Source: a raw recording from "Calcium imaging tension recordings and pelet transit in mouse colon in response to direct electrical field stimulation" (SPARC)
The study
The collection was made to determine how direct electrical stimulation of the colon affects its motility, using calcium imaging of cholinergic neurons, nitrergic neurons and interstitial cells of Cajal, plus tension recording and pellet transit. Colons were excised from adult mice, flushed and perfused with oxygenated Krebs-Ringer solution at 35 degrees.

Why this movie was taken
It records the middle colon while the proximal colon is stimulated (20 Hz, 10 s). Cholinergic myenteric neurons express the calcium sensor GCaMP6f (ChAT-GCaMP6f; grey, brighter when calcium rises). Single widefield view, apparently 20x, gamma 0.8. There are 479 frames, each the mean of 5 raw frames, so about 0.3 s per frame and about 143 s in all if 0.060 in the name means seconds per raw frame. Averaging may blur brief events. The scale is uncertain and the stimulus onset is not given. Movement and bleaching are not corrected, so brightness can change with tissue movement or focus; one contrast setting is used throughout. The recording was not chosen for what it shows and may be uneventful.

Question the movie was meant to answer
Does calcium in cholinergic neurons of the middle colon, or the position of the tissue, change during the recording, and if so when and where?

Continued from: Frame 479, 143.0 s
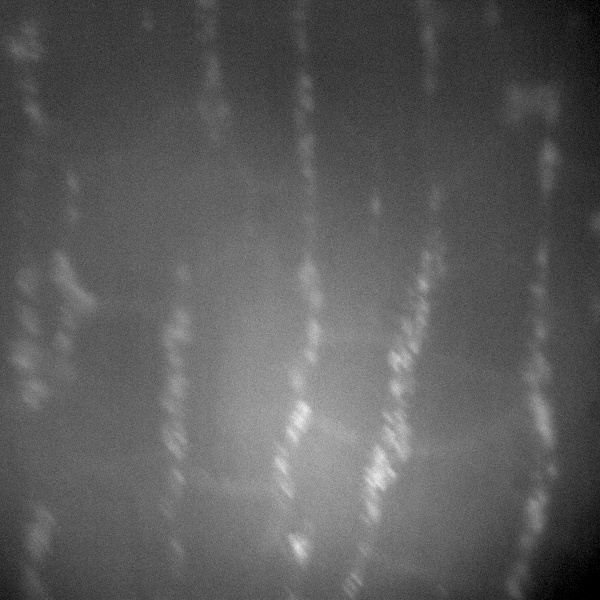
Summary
Cholinergic myenteric neurons in ganglia between the muscle layers excite muscle and relay signals along the colon. For the first 36 s only isolated sites fired, including the branched ganglion's tip at 1.8–4.2 s and the oblique outermost ganglion's tip near 23 s, while the wall cycled along its chains about every 4 s. Near 37 s neurons in every chain and all the visible internodal strands brightened together. Some cells stayed bright until about 48.5 s, and the wall's cycling fell to about a third of its speed. At about 49.5 s a large contraction began: chain spacing fell about 14% by 53.9 s and chains shortened roughly a tenth. Spacing recovered by about 61 s, but rhythmic circumferential shortening relaxed only by about 90 s. The 4 s cycle then shrank, with sparse firing, until a fast oblique jerk at 143.0 s. The oblique tip fired again near 87 and 139 s.

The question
Yes, both change. Calcium rises across the network from about 37 s, peaks near 39–40 s and subsides unevenly by about 48.5 s; many cells do not join. Focus shifts affect its amplitude, but not readily its spread through somata and strands. Position changes most from 49.5 to 60 s; compared with 0.0 s, ganglia at 143.0 s have slid along their chains, the Y-shaped ganglion nearly twice as far as the outermost chain. The movie carries no stimulus marker, but four sister neuron recordings rise at 36.4–37.9 s too, so the recruitment is probably stimulus-locked. Large movements at roughly 50–56 s there suggest the contraction is evoked as well. A sham-stimulated control is still missing.

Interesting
First, neurons were active while the wall was quiet, and the contraction came about 12 s after recruitment began, as that activity ended. Descending inhibition may hold the muscle still, with contraction on release; nitric oxide is known to suppress interstitial-cell calcium in mouse proximal colon (PMC6416298). The order is clear, but the inhibition is inferred. A stimulus marker, sham trials, a nitric oxide synthase blocker and simultaneous tension recording would test it.

Second, the sliding repeats about every 4 s and the central chain shortens and lengthens with it after the contraction. This matches pacing by submucosal interstitial cells at about 15 per minute (PMC7806270), and makes passive rocking less likely. Tetrodotoxin should spare the rhythm, and nifedipine should reduce the movement.

Third, the oblique tip fired three times, about 65 and 52 s apart, but barely brightened during the recruitment. It may have its own slow drive. I am confident of the recurrence, not of a period or the cell's identity. Longer recordings with hexamethonium, then tetrodotoxin, would test synaptic and spike dependence.

